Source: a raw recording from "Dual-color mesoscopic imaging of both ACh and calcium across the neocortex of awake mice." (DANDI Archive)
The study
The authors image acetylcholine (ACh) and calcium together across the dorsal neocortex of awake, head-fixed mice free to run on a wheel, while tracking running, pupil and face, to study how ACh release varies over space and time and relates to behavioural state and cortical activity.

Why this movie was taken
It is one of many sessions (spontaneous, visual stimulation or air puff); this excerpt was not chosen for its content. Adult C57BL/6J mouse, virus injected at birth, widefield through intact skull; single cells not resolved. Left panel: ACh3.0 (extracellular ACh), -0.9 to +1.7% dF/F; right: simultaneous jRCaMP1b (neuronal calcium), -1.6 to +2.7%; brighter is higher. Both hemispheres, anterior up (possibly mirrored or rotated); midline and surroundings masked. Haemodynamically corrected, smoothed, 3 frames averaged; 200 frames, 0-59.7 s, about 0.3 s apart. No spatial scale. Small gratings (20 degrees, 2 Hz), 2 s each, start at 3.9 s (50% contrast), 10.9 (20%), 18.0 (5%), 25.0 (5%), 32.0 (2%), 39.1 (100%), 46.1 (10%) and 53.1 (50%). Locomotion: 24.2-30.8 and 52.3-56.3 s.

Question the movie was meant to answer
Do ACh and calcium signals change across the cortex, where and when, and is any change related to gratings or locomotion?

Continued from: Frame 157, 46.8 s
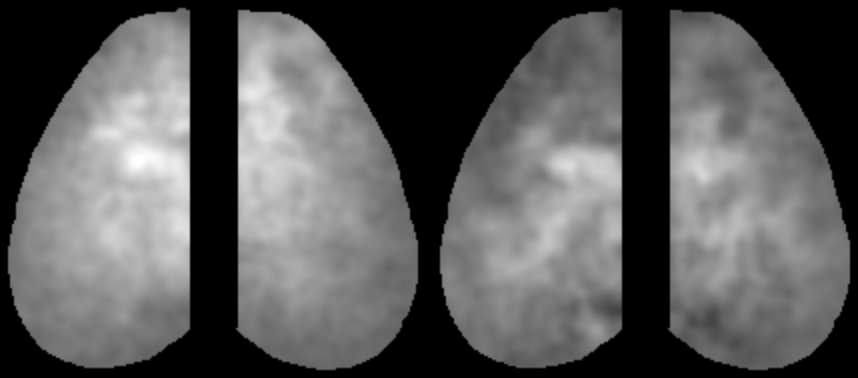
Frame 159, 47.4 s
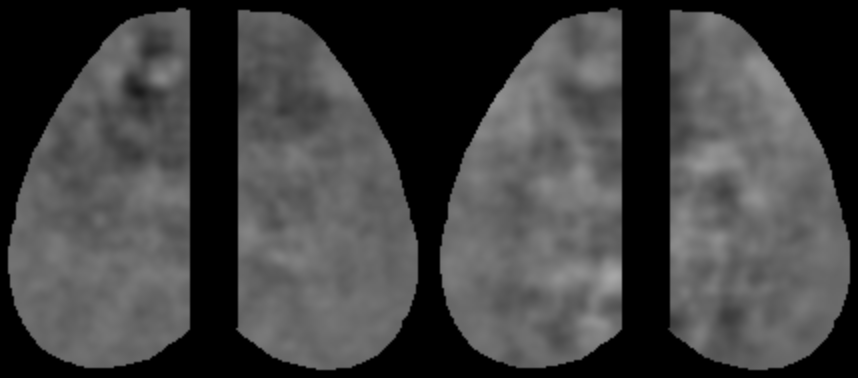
The "switch" to a more aroused pattern proves to be a pulse: cortex leaves it within about 0.6 s while the 10% grating is still on, so cholinergic tone again does not follow the stimulus's duration. ACh3.0 has dropped across both hemispheres by 47.1 s to a mild elevation, and by 47.4 s is below baseline over frontal cortex but near baseline posteriorly. Basal forebrain axons probably stopped firing and acetylcholinesterase cleared the transmitter. Adjacent dark and bright frontal spots in one hemisphere suggest movement or residual blood signal.

Calcium collapses faster, with central and posterior activity near or below baseline by 47.1 s. It partly recovers by 47.4 s as ACh keeps falling, mildly in frontal-lateral cortex on both sides and more in one hemisphere's posterior medial cortex, so this does not need extra ACh. The posterior patch appears 1.3 s after grating onset and resembles earlier ones without gratings, so a delayed visual contribution is possible but unproven.

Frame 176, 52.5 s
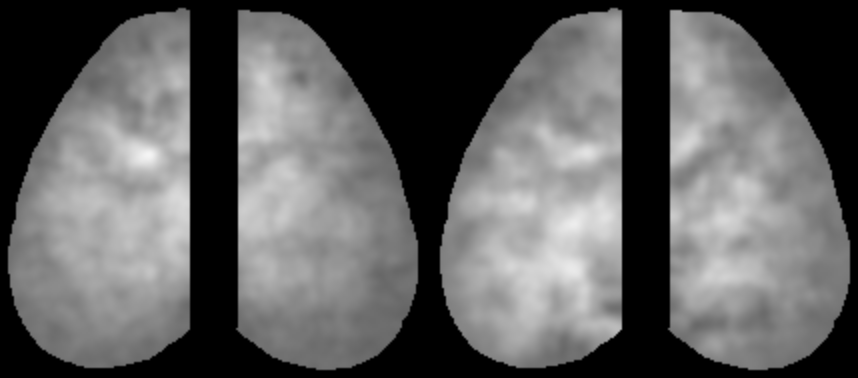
Basal forebrain axons probably swing between weak and synchronous release before a second running bout pushes the cortex into its aroused pattern. ACh3.0 deepens across both hemispheres at 48.3 s, beyond the display range in medial frontal and central patches of one, while calcium is only slightly low. Residual blood signal could therefore exaggerate the low. Both signals are widely high at 49.2 s, with no grating or running, then fall by 49.8 s: calcium is deeply low in medial patches while ACh is near baseline, and frontal ACh sinks from 50.1 to 51.3 s.

At 51.6 s, 0.7 s before running, central and posterior ACh and frontal calcium flash up in both hemispheres, but ACh is low again at 51.9 s. This is a single brief pulse, perhaps a twitch, rather than a steady build-up, and the 49.2 s surge led to no run. At 52.5 s, just after running starts, ACh surges in central cortex ahead of frontal cortex and central and posterior calcium rises strongly, repeating the first onset's pattern before the next grating. One hemisphere's intense frontal-central ACh patch borders a calcium streak, suggesting some movement artefact.

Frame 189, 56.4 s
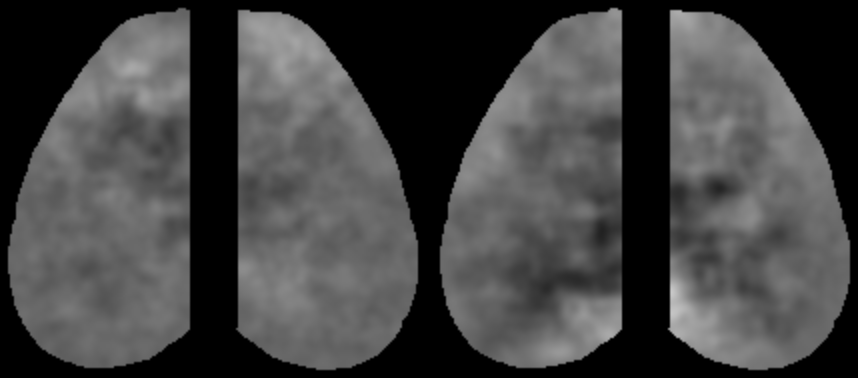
Running repeats the two-stage cholinergic response of the first bout: a widespread surge at onset, then release confined to frontal cortex. ACh3.0 is high across frontal and central cortex at 53.1 s. Posterior levels then fall to near baseline by 54.3-54.6 s, while medial frontal ACh stays at about +0.9% on both sides until 55.8 s. Frontal basal forebrain inputs probably keep firing as release slows elsewhere. Frontal ACh is falling by 56.1 s and has largely collapsed at 56.4 s, as running stops, so its one-second persistence after the first run is not a fixed rule.

Calcium peaks at 53.1 s, beyond the display range in one hemisphere's central cortex, just as the 50% grating starts, so running or arousal is the likelier drive. The hemisphere that answered earlier gratings gains nothing over its counterpart, so no visual response shows during this run. Central activity drops by 54.6 s, rebounds at 55.5-55.8 s, more on one side, then falls below baseline. Posterior medial activity, probably in retrosplenial or medial visual cortex, stays raised on both sides from onset to 55.8 s, favouring a state-related drive. A narrow spot beside the midline, dark at 53.1 s and bright from 55.5 s, may instead follow a large vessel.

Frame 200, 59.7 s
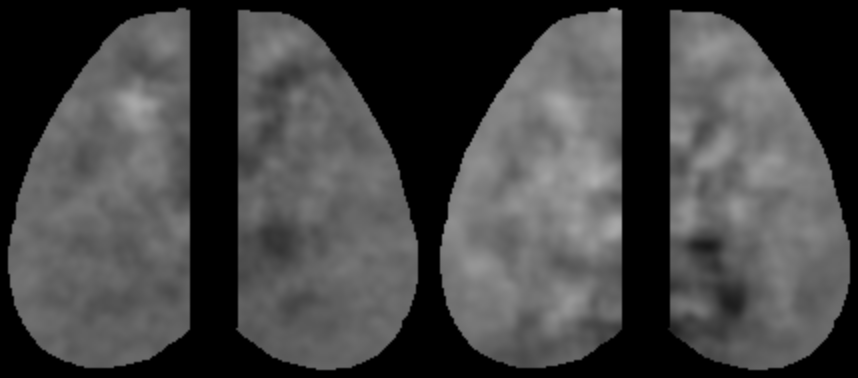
Acetylcholine falls after the run, then basal forebrain axons probably release one more pulse, which builds in central cortex before frontal cortex. ACh3.0 sinks over medial frontal cortex on both sides from 57.0 to 58.2 s, as after the first run, while posterior levels stay near baseline. At 58.5 s it jumps across central cortex; medial frontal cortex catches up at 58.8 s and holds at 59.1 s, and by 59.7 s only a one-sided frontal patch remains. Central inputs may fire earlier, or frontal cortex may climb from a deeper low. Without running or a grating, spontaneous arousal or facial movement is likely.

A one-sided bright spot beside the posterior midline persists to about 57.9 s; it was dark during the surges and brightens seconds later, so residual vascular signal is its likeliest source. Calcium falls widely by 58.2 s, then recovers partly in central cortex with the ACh rise, mainly in one hemisphere, and frontally by 59.1 s, while the other hemisphere's posterior medial cortex stays low.

Overall, state shifts, including running, explain the large cortex-wide changes in both signals, while gratings of 20% and 100% probably add only a small, brief, one-sided calcium response in visual cortex.

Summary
Basal forebrain axons release acetylcholine across the dorsal cortex, where acetylcholinesterase clears it. Local neurons are driven mainly by glutamatergic thalamic and cortical input, and ACh adjusts their excitability. In this movie, ACh3.0 rose and fell in mostly bilateral pulses lasting about 0.3 to 2 seconds, largest in medial frontal or central cortex and smallest at the posterior margin. Pulses came without a running bout (8.4, 12.9-14.1, 21.9, 39.9, 42.9, 46.8, 49.2 and 58.8 s), probably with brief arousal, facial or small body movement. Running onset brought a widespread surge of both signals (24.3-24.9 and 52.5-53.1 s). Frontal ACh was then raised through most of each bout, while posterior ACh returned to near baseline. After both runs frontal ACh sank, and calcium reached deep lows after the first (33.0 s). The two signals usually rose together, including in frontal cortex at 21.9 and 39.9 s, but separated at times: frontal calcium rose at low ACh (19.5, 20.4, 39.6 s), and frontal ACh rose without frontal calcium (42.9, 58.8 s).

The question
The movie answers partly. Both signals clearly change, with different maps: ACh mainly medial frontal and central, calcium mainly central and posterior. Locomotion is the best-supported association: both onsets brought widespread rises and ACh fell around or after each stop (32.1-33.0, 56.1-57.0 s). However, there are only two bouts, and similar shorter pulses occurred without running; a flash at 51.6 s, just before the second bout, had ended by 51.9 s. Gratings probably evoked a small local response: calcium in one hemisphere's posterior-lateral, likely visual, cortex rose about 0.8% over its counterpart within half a second of the 20% and 100% gratings (11.1-11.4, 39.3-39.6 s). The same place brightens to most strong gratings in another session of this mouse. The 2% and 5% gratings gave none, the 10% was inconclusive, and the 50% gave no early one, once from a calcium lull and once during running. With single presentations the contrast dependence is unproven. The ACh pulse at 39.9 s followed the 100% grating, but similar ones occurred without gratings. Pupil area is known only in 3 s averages: it widened during the first run and after the second began, and changed little around the 39.9 s pulse. Facial movement is not shown.

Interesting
First, frontal ACh outlasted the widespread surge in both runs (27.3-31.8 and 54.3-55.8 s), and frontal ACh also stays above posterior ACh during a run in another session of this mouse. Distinct basal forebrain groups may carry transition and sustained-state signals; separate groups are known to supply different sensory areas in mice (PMC4837153). Confidence is moderate; uneven sensor expression is an alternative. Averaging many bouts with an ACh-insensitive mutant sensor, then imaging region-specific axons, would test this.

Second, ACh and calcium were correlated outside running (about 0.6-0.7 within each region), yet clearly separable in single events. A shared arousal drive with separate local gating would explain both; driving cholinergic axons alone did not activate visual cortex neurons in other work (PMC11281783). The mismatches are fairly secure, their cause uncertain, and shared movement or blood signal could inflate the correlation. Optogenetic release with muscarinic or nicotinic blockers, plus cell-type-specific imaging, would test this.

Third, several ACh pulses appeared in central cortex one frame or more before frontal cortex (12.9, 24.3, 46.5, 58.5 s), though the 39.9 s pulse was frontal from the start. Input timing may differ between regions, or frontal cortex may climb from a deeper low. Confidence is low. Faster imaging aligned to facial movement, with axon recordings from both regions, would separate these.

